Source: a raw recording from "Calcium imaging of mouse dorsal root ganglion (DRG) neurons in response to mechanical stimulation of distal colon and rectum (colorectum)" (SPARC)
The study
The authors record mouse dorsal root ganglion (DRG) neurons while the attached distal colon and rectum (colorectum) is stimulated mechanically, then chemically, to characterise colorectal sensory neurons and map their positions in thoracolumbar and lumbosacral ganglia.

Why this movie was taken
It is one of many recordings collected across ganglia, animals and stimuli, not chosen for what it shows. It films a live ex vivo T12 DRG from a female mouse, 20.1 weeks, zymosan group (treatment not explained in the record). VGLUT2 sensory neurons express GCaMP6f (brighter when calcium rises); only a small share of a ganglion's neurons serve the colon. The stimulus, inferred from the file name, is probably graded colorectal distension (15 to 60 mmHg); onset times are not recorded. Top: widefield fluorescence, reduced in size. Bottom: the same field, aligned, showing each spot's rise over baseline relative to its surroundings (black none, white 4%), lightly smoothed in space and time. It hides field-wide changes; focus shifts, movement or drifting debris can light it up, and rings or crescents during tissue shifts are probably dust on the optics. There are 175 frames over 0 to 34.8 s, one kept in 12, so brief events may be missed. Scale unknown; the record's pixel size and frame rate do not fit this file.

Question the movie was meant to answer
Does fluorescence change in any individual neurons of this ganglion during the recording, and if so where and when?

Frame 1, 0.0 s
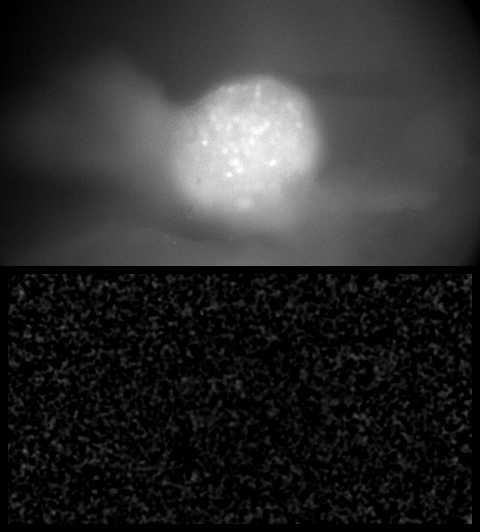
The T12 ganglion is at rest as the recording opens, with no cell body showing a calcium rise above its surroundings. The rounded ganglion packs together the somata of sensory neurons, and the dim, blurred tissue running off either side is probably its root and spinal nerve. Each neuron sends one branch to a peripheral target and another to the spinal cord. In colorectal afferents, stretch of the gut wall opens mechanically gated channels at the endings. If spikes result, they travel up the axon and can invade the soma, where voltage-gated calcium channels open and GCaMP6f brightens within a fraction of a second, then fades more slowly as calcium is cleared.

The distension, if that is the stimulus, therefore asks which few somata receive colonic input, since most neurons here serve skin, muscle or other viscera. A couple of dozen somata already stand out against the diffuse glow of deeper, out-of-focus cells. That steady brightness could reflect strong GCaMP6f expression, higher resting calcium or a position near the focal plane, so it does not show firing. The change map holds only fine speckle, no stronger over the ganglion than outside it, which gives a quiet baseline for judging later responses.

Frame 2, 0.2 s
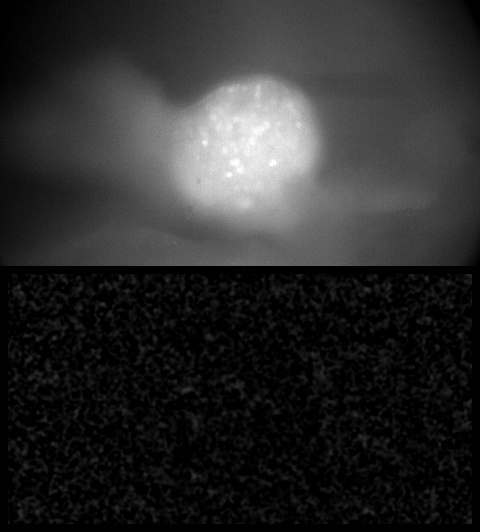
The T12 neurons stay at rest over this fifth of a second, with no soma showing a calcium rise that stands clear of the noise. GCaMP6f can brighten within this time if a burst of spikes invades a cell body, but the bright somata keep the same positions and relative brightness. The speckle in the change map has weakened a little everywhere, including outside the ganglion, so this is noise rather than neurons quieting.

One faint, elongated smear appears at the ganglion's margin, on the side of the broader nerve or root. It is barely above the speckle and is not shaped like a round soma, so a slight tissue shift along that steep brightness edge is more likely than firing. The silence fits either a colorectum not yet stretched or afferents still below threshold, and without stimulus times these cannot be told apart.

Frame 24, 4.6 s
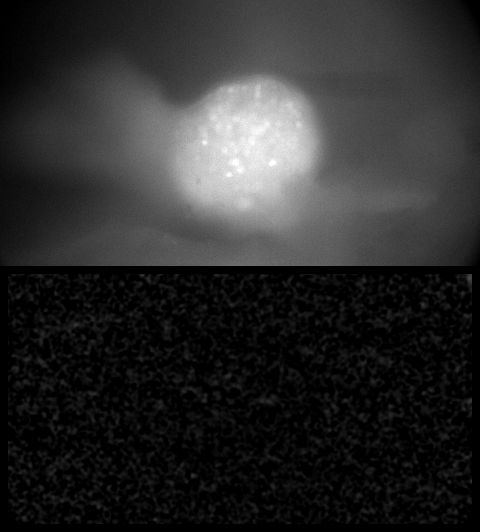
The T12 neurons stay quiet over these 4.4 s, with no soma showing a sustained calcium rise. The brightest cell bodies keep their places and relative brightness, so that brightness is a stable property of the cells, such as GCaMP6f level, resting calcium or depth, rather than the tail of a recent burst, which would probably have dimmed visibly as calcium was cleared.

The faint smear at the ganglion's margin comes and goes, sometimes as a thin arc, and never builds into a round spot. That supports the earlier reading of slight movement or dust rather than firing. A weak patch now lies near the central cluster of bright somata, but it barely exceeds the speckle and cannot yet be called a response.

Colonic afferents in this ganglion, if any are in view, are therefore either unstimulated, below threshold or firing too sparsely to raise somatic calcium detectably. Single spikes or brief events between the kept frames could be missed.

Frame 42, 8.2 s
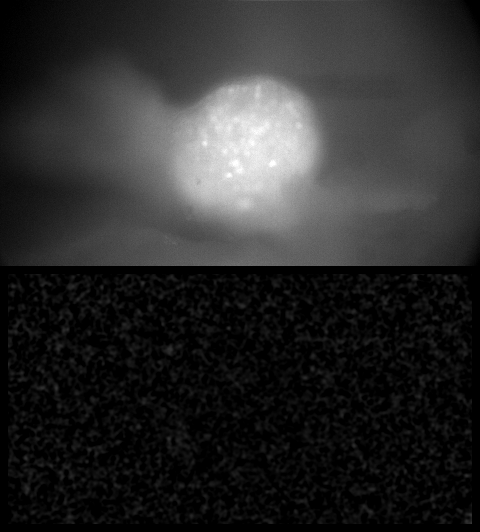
The T12 neurons remain at rest through 8.2 s, and no soma shows a calcium rise that lasts or stands above the speckle, but the ganglion itself begins to be displaced. From about 7.2 s all the bright somata move together by a very small amount, about 0.3% of the ganglion's width by 8.2 s, and do not spring back. A shared, held shift like this would be expected if the attached colorectum filled and pulled gently on the nerve, although slow drift cannot yet be excluded. If it is a first low-pressure distension, it recruits no detectable neuron here.

The weak patch beside the central cluster of bright somata has faded without growing, so it was most likely noise rather than the start of a response. A neuron driven by maintained stretch would probably keep firing and build up somatic calcium over several frames. The faint patches that come and go now lie mainly in the blurred nerve or root tissue and at the ganglion's edge beside it. They have no soma shape and do not persist, so they give no evidence of spikes travelling in the axons there.

More than eight seconds of silence shows little detectable spontaneous activity among the neurons in focus.

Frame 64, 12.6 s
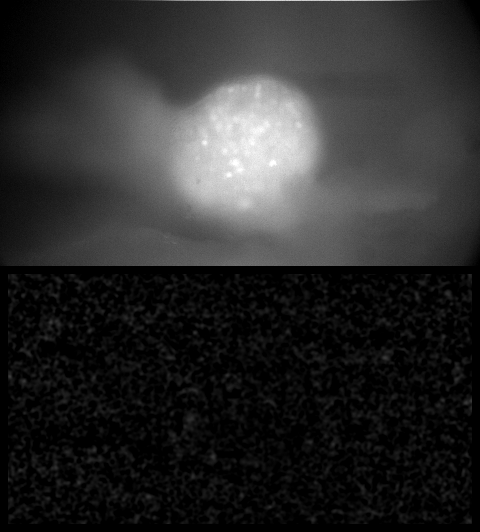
The T12 neurons still show no calcium response at 12.6 s, although the ganglion has now been displaced and released. The shift that began near 7.2 s holds at about 0.3% of the ganglion's width until 11.6 s, then relaxes within about 0.4 s to the starting position. A shift held for nearly 5 s and then let go fits a pull that is applied and released better than drift. In lumbosacral preparations of this kind, the colorectum is distended in 5 s steps of 15, 30, 45 and 60 mmHg (PMC6513768), so this could be the lowest step acting through the nerve. No soma brightens during it or on release.

The patch at the ganglion's margin, on the side of the broader nerve or root, nearly vanishes around 10.4 s and is clearest near 11.8 s, just as the ganglion moves back. By 12.6 s it has weakened again, with a thin arc beside it. A firing soma would probably give a compact spot with a quick rise and slower decay. This diffuse, shape-changing signal instead fits tissue moving across the steep brightness edge, or dust on the optics. Any colonic afferents in focus remain without detectable somatic calcium entry.

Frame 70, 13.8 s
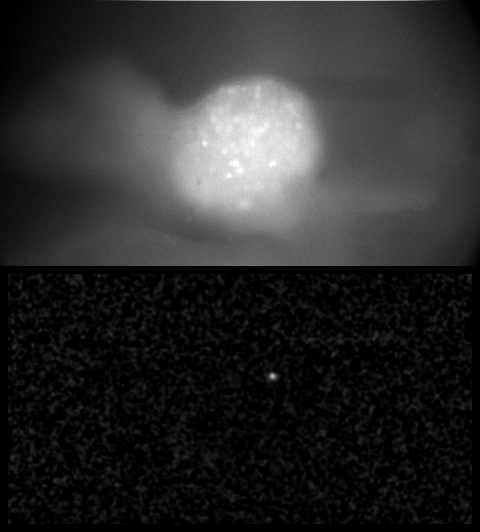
One neuron in the ganglion has now begun a calcium response, the first convincing one in this recording. A compact, soma-sized spot emerges at about 12.8 to 13.0 s in the half of the ganglion away from the broader nerve or root. It stays in place and strengthens, with little change around 13.4 s, to a rise of nearly 4% at 13.8 s. Persistence, fixed position and round shape separate it from the noise and from the margin patch, which fades meanwhile.

A single spike would probably give a quick rise and then decay, so a climb over most of a second suggests repeated spikes are invading the soma, with calcium entering faster than it is cleared. Glow from deeper tissue dilutes the change, so the true rise is probably larger. The cell does not coincide with any of the brightest somata, which stay unchanged, so resting brightness did not predict responsiveness.

The firing does not follow a visible pull on the tissue. The ganglion lies still at its starting position when the soma starts to brighten, about 1 s after the earlier shift was released, and moves again only from 13.6 s. If these shifts mark distension, the neuron began to fire between two steps. Spontaneous firing fits this better than a threshold crossed at stretch onset, although gut pressure is not recorded.

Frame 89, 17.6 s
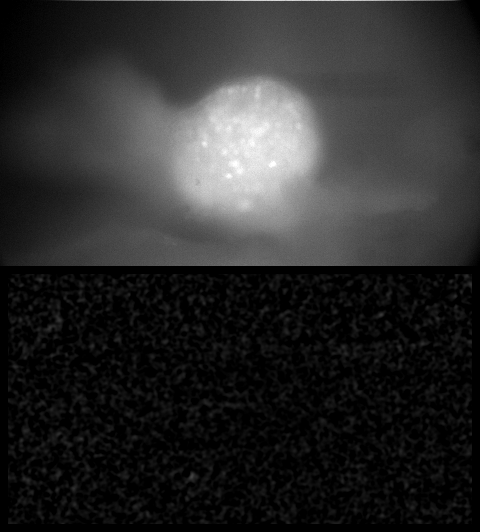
The responding neuron's calcium transient has ended, and no other soma has joined it. Its signal peaks at 14.0 to 14.2 s at just over 4%, is already falling at 14.4 s, is below half by 15.0 s and is lost in the speckle by about 16 s. Calcium entry therefore probably stopped or slowed greatly around 14.2 s, leaving pumps and mitochondria to clear the soma over the next second or so. The whole event lasts nearly 3 s and looks like one short burst.

The ganglion meanwhile makes a second shift in the same direction as the first. It starts at 13.6 s, is complete by about 14.2 s and holds at about 0.7% of the ganglion's width through 17.6 s, roughly twice the first shift. A larger repeat of the same held movement strengthens the idea of graded distension pulling through the nerve. The neuron began to brighten before this shift, and its calcium falls while the shift is held, so it is not signalling maintained stretch. A rapidly adapting afferent would be expected to start with the pull rather than before it, so an independent spontaneous burst is likelier.

The fading happens with the tissue held still, which also argues against movement or focus as its source. The margin patch only flickers weakly.

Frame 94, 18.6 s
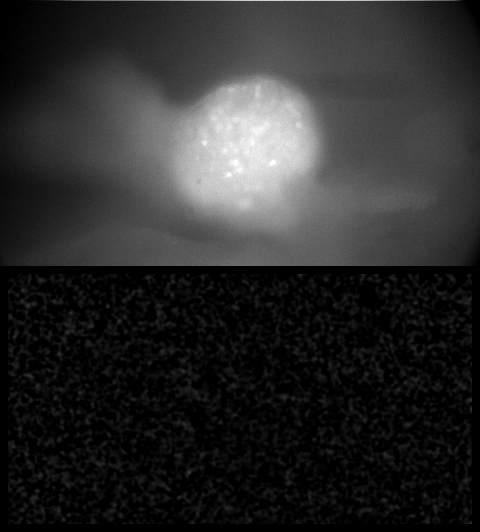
The ganglion springs back to its starting position, and the T12 neurons stay quiet as it does so. Between 18.2 and 18.4 s all the bright somata return together by about 0.6% of the ganglion's width, ending a shift held for nearly 5 s. This abrupt release matches the end of a distension step better than drift does. No soma brightens with it, so there is no sign of a discharge at the end of stretch. The neuron that responded earlier stays at baseline through 18.6 s, more than four seconds after its peak, having been silent through the last part of the held shift as well.

A tiny spot at the ganglion's lower edge, on the side of the broader nerve or root, appears at 17.6 s, is missing at 17.8 s, returns from 18.0 to 18.4 s and has nearly gone by 18.6 s. It never builds up or decays like a calcium transient. It also starts before the tissue moves, so debris at this edge, or movement past dust, is likelier than a firing cell. The faint margin patch flickers just as weakly.

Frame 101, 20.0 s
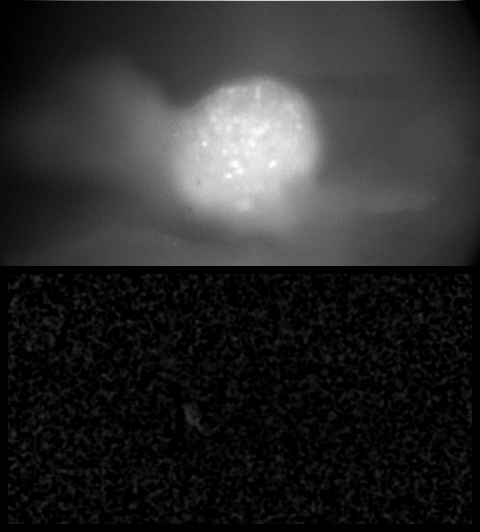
The T12 neurons show no new calcium response through 20.0 s, but a third pull on the ganglion is just beginning. The ganglion rests at its starting position from 18.6 to 19.8 s. Between 19.8 and 20.0 s all its bright somata jump together, in the same direction as before, by about 0.8% of the ganglion's width. The three shifts start about 6.4 s apart, which is regular enough to suggest a timed stimulus rather than drift or spontaneous gut contraction. The likeliest one is stepped colorectal distension, although no pressure is recorded.

The neuron that fired earlier stays at baseline about six seconds after its peak and does not react to this onset, and the brightest somata keep their relative brightness.

The patch at the ganglion's margin, beside the broader nerve or root, is lost in the speckle at 19.2 s, returns as a faint oblique streak by 19.8 s and becomes slightly stronger by 20.0 s. Smoothing in time can spread the jump into the frame before it, so this fits movement across a steep brightness edge. Firing in one neuron would not displace its neighbours.

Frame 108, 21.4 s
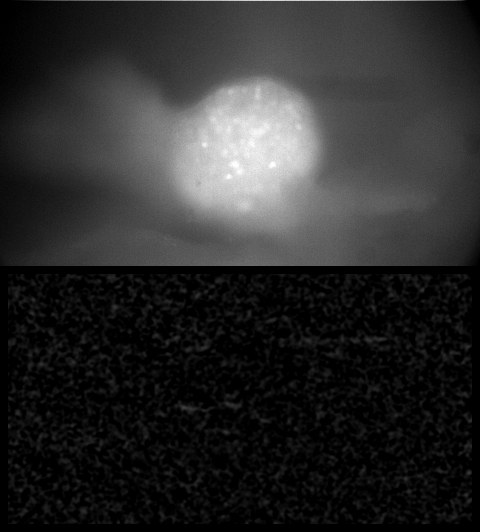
The T12 neurons give no calcium response to the third pull, which reaches its full extent and then holds. All the bright somata are displaced by about 1.2% of the ganglion's width by 20.4 s and stay there to 21.4 s, keeping their relative brightness. This shift is nearly twice the second one, which was twice the first. If the shifts report distension, the pressure is rising step by step, yet the onset of this larger step recruits no detectable soma. The neuron that fired earlier remains at baseline, so a stronger pull does not reproduce its burst.

The margin patch gives way to a thin streak by 20.4 s, and a similar streak appears inside the ganglion, among the somata. Both persist to 21.4 s without becoming round. They appear with the jump and hold while it holds, so they most likely mark fixed dust that no longer lines up with the tissue. By 21.4 s a longer faint line also follows the edge of a dark band well outside the ganglion, where no somata are visible and firing would not be expected.

The size and steadiness of the shift make simple drift unlikely.

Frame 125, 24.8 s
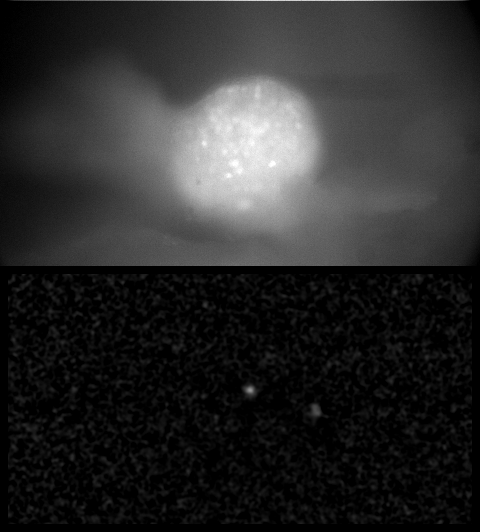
Two neurons now brighten together, the first joint response in this recording. One soma lies near the middle of the ganglion; the other sits at the margin away from the broader nerve or root. The margin site is faintly suggested from 22.0 s, both are distinct by 23.2 s, and both climb to about 24.4 s. By 24.8 s the central cell holds a rise of about 3%, while the margin cell, at about 2%, has begun to weaken. A rise over about a second suggests repeated spikes, with calcium entering faster than it is cleared.

Both climbs happen while the ganglion is held still in its third displaced position, so movement does not explain them. They begin about 3 s after that shift started, so neither cell simply signals stretch onset. A slow build-up of wall tension, a gut contraction or coincident spontaneous bursts would all fit. Neither is the cell that fired at 13 s, which lies well apart from both and stays at baseline. The margin cell is probably a real neuron, because a compact soma at the same spot also brightens in other recordings of this ganglion, including during mucosal shear.

The inner streak becomes a ring and, with the opposite-margin streak, vanishes by 24.8 s, as the ganglion starts to spring back, consistent with dust.

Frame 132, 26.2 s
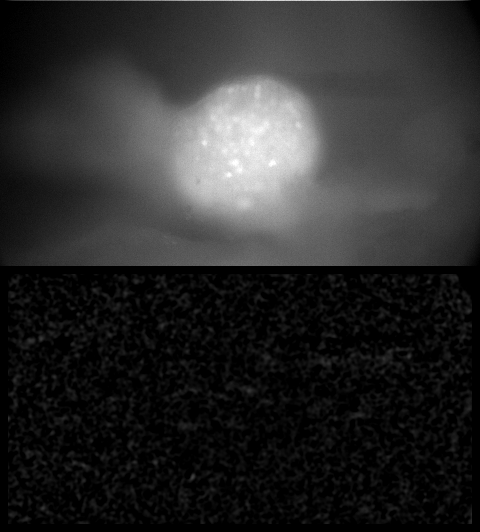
Both neurons return to baseline, so their joint discharge was brief. The margin cell, already weakening at 24.8 s, is faint by 25.6 s and lost in the speckle by about 26.0 s. The central soma declines more slowly, stays distinct at 25.6 s and is barely detectable by 26.2 s. Calcium entry has probably stopped or become sparse in each cell, letting clearance win. The staggered decline could reflect an earlier end to firing at the margin, or simply its weaker signal reaching the noise sooner. The central transient lasts about 3 s, close to the earlier single-cell event.

The ganglion springs back to its starting position between 24.6 and 25.2 s, ending a third shift of nearly 5 s, and then lies almost still. The two declines begin around this release. If it marks the end of a distension step, loss of stretch could have ended the firing, but two short bursts that happened to finish here would look the same. Movement may have added to the margin cell's fall, which overlaps the return. The central soma's main fall comes after 25.6 s, when the tissue is steady, so it is calcium clearance rather than displacement.

A faint streak along a dark band outside the ganglion accompanies these changes and does not suggest firing.

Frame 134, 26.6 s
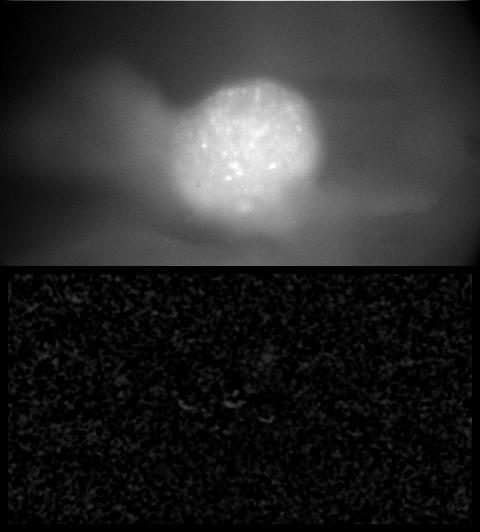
The ganglion makes its fourth and largest movement, and no neuron shows a convincing calcium response at its onset. Between 26.4 and 26.6 s all its bright somata jump together by about 2% of the ganglion's width, in the same direction as the earlier shifts, while keeping their relative brightness. The jump comes about 6.5 s after the third began, on the same regular schedule, and is larger again. Four shifts of increasing size fit four rising distension pressures pulling through the nerve, as in the 15, 30, 45 and 60 mmHg series used in such preparations (PMC6513768). A bath or stage disturbance would not be expected to be graded and timed like this. The pressure itself is still inferred.

Three faint crescents appear among the somata only with this jump, and all curve the same way. Somata filling with calcium would brighten as rounded spots, each with its own timing, so the crescents most likely reflect displacement against fixed dust or imperfect alignment.

The tiny spot at the ganglion's lower edge is visible through 26.4 s and disappears with the same shift, which further supports a movement or debris origin. The central neuron has fallen to the level of the speckle, with no renewed discharge.

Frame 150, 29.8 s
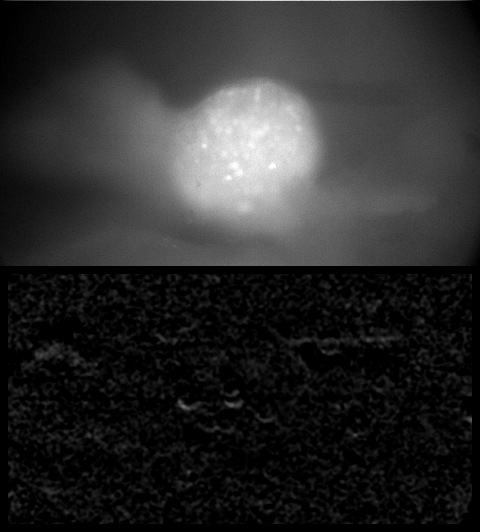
No T12 neuron shows a convincing calcium response through 29.8 s, although the ganglion is held at its largest displacement. The shift stays at about 2% of the ganglion's width for more than three seconds. If it marks the strongest distension, an afferent coding stretch intensity should fire most now. The three cells that brightened earlier show no second burst: after allowing for the shift, each stays within about 1% of its baseline. That argues against their coding distension pressure, although a failing or desensitised ending, or a very weak discharge, is not excluded.

The crescents that appeared with the jump strengthen by 27.2 s, then hold their shape and place for more than two seconds, joined by a fainter wavy line. None fills in to a round soma or decays as calcium would when cleared. Their persistence supports a lasting displacement against fixed dust or imperfect alignment, rather than a group of cells firing together.

Around 29.8 s a line returns along the dark band outside the ganglion and a diffuse patch appears in the blurred broader nerve or root. Neither resembles a soma, and their joint appearance suggests further slight movement or a change in depth rather than axonal firing.

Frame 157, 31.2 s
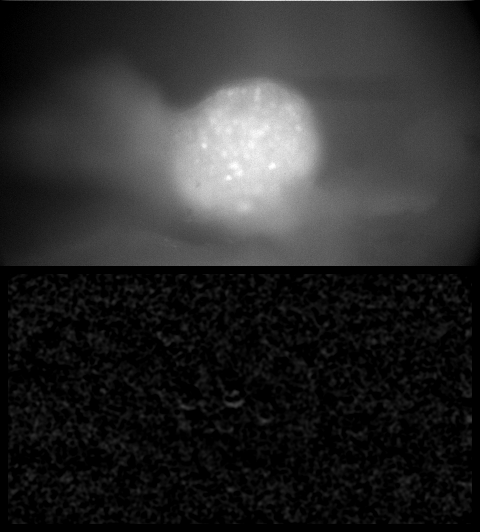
The T12 neurons remain without a detectable calcium response through 31.2 s, and the ganglion is still held at its largest displacement. The bright somata stay about 2% of the ganglion's width from their starting position right up to 31.2 s, so the pull has not eased. Nearly 5 s of the strongest displacement therefore passes without recruiting the neurons that fired earlier, or any other in focus. If it reflects distension, these cells lack a sustained response to it.

The diffuse patch in the broader nerve or root fades quickly, and the line along the dark band outside the ganglion weakens with it by 30.4 s, then briefly flickers back around 30.6 s. Axonal firing would not be expected along a line in tissue without visible somata, so both fit slight changes in depth or position better.

The crescents among the somata persist with little change to about 30.8 s and look weaker at 31.2 s, with the central one clearest. None has filled in to a soma shape. The change map is smoothed in time, so this last weakening does not show that the tissue has begun to relax. Their steadiness while the displacement is steady again points to fixed dust rather than calcium in several cells.

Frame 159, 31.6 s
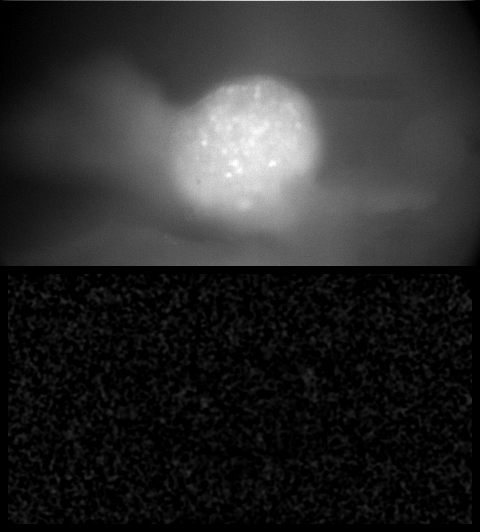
The ganglion snaps back almost to its starting position, and no T12 neuron shows a convincing calcium response to the release. Between 31.2 and 31.4 s all the bright somata return together by nearly 2% of the ganglion's width while keeping their relative brightness, then hold still to 31.6 s. The displacement had lasted about 4.8 s, the same as the three before it. Matching durations, regular spacing and rising size make a timed, graded distension that ends here the likeliest cause, although pressure is not recorded. No discharge follows the release.

The crescents among the somata are lost in the speckle with the same step, apart from a bare trace of the central one at 31.4 s. Calcium clearance would not be expected to end in several cells at the moment the tissue moves, so this strongly supports displacement as their source.

A very faint patch lies near the ganglion's margin away from the broader nerve or root at 31.4 and 31.6 s. It barely exceeds the noise and follows the movement, so it is not yet evidence of firing.

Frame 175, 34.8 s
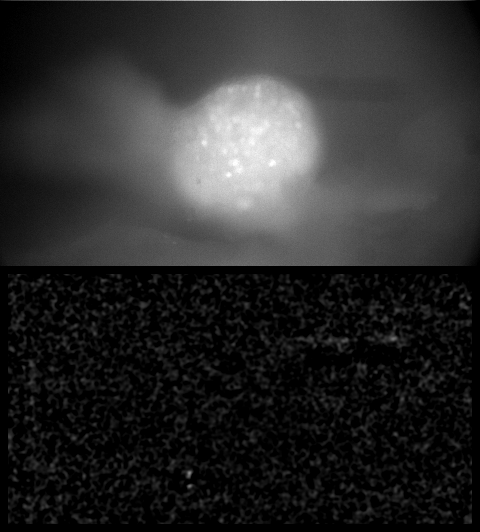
The T12 neurons end the recording at rest, with no soma showing a sustained calcium rise after the ganglion's return. The last small part of the displacement relaxes over about 1.5 s, as tissue released from a pull would. The faint patch at the margin away from the broader nerve or root fades without growing into a response. Another diffuse patch, near the opposite margin around 33.2 s, is just as short-lived.

At 34.8 s a line is clear along the dark band outside the ganglion, and two tiny spots appear at the ganglion's lower edge, close to the earlier one. Debris, fixed dust or slight movement is likelier than firing. Speckle also strengthens everywhere, as in the opening frame, probably because smoothing has fewer frames at the ends.

Across the movie three cells brightened: one at about 13–16 s, and the central and margin cells at about 23–26 s. None followed the pulls on the ganglion in a graded way. The first began between two shifts, the other two began about 3 s into the third, and the largest shift evoked nothing. This looks more like sparse ongoing activity than coding of distension, so none can be called a colorectal afferent.

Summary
Sensory neurons in this T12 ganglion carry signals from peripheral organs to the spinal cord. When spikes invade a soma, voltage-gated calcium channels open and GCaMP6f brightens, then dims as calcium is cleared. Few of these neurons would serve the distal gut: in male mice, tracing from the distal colon labels mainly L6 neurons and only scattered ones at T10–T12 (PMC11263295).

The ganglion was displaced four times in the same direction, at about 7.2–11.6, 13.6–18.2, 20.0–24.6 and 26.6–31.2 s, by about 0.3, 0.7, 1.2 and 2% of its width. Each shift lasted nearly 5 s and was then released. This matches stepped distension (15, 30, 45 and 60 mmHg for 5 s each in PMC6513768) pulling through the nerve. A ganglion from another mouse, recorded during labelled distension, moved on the same spacing, and this ganglion did not move in such steps during mucosal shear. The pressure itself is inferred.

Three cells brightened, none in step with the shifts. One rose from about 12.8–13.0 s, between the first two shifts, peaked at 14.0–14.2 s and was lost by about 16 s. A central cell and a margin cell rose from about 23 s, some 3 s into the third shift, and faded after its release. The fourth and largest shift evoked no response.

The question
Yes: fluorescence rises in two individual neurons, and very probably in a third. The first lies in the half away from the broader nerve or root (13.0–15.8 s, just over 4% at 14.0–14.2 s). The second is near the ganglion's middle (23.0–26.2 s, about 3% at 24.0–24.8 s). The third is at the margin away from the broader nerve or root (about 23.0–25.8 s, about 2% at 24.4 s). All three are compact and fixed in place, and their rises survive correction for movement. The margin cell is the weakest here, but a compact soma at its position also brightens in three other recordings of this ganglion.

The crescents (26.6–31.2 s), edge patches, lines and tiny spots are better explained by movement, debris or dust. Crescents at the same places appear in another recording at a different focal depth, as dust on the optics would. Deep, brief or ganglion-wide responses could be missed. Nothing here shows that any of the three serves the colorectum.

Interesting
1. The first neuron may fire on its own. It began about 1 s after one shift ended and about 0.6 s before the next, and ignored the larger shifts. The same soma also brightens once or twice in each of three other recordings of this ganglion, including two made during mucosal shear. Confidence is high that it is a real neuron and moderate that its firing is spontaneous. Long recordings with no stimulus, with and without cutting the colonic nerve, would test this.

2. The displacement can serve as a stimulus record. Its regular spacing, equal duration and rising size point to distension, with fairly high confidence. The central and margin cells started late in the third shift and faded around its release, so slow wall tension, a contraction or coincidence could explain them. Silence in the fourth shift counts against simple pressure coding. A synchronised pressure trace, gut video, repeated steps and retrograde labelling from the colon would separate these.

3. The brightest somata kept their relative brightness, and none of the responding cells was among them. Resting brightness may reflect reporter level, depth or resting calcium rather than excitability. I am fairly sure of the stability, but not of its cause. A final potassium depolarisation, ratiometric calcium imaging and staining for GCaMP would test this.

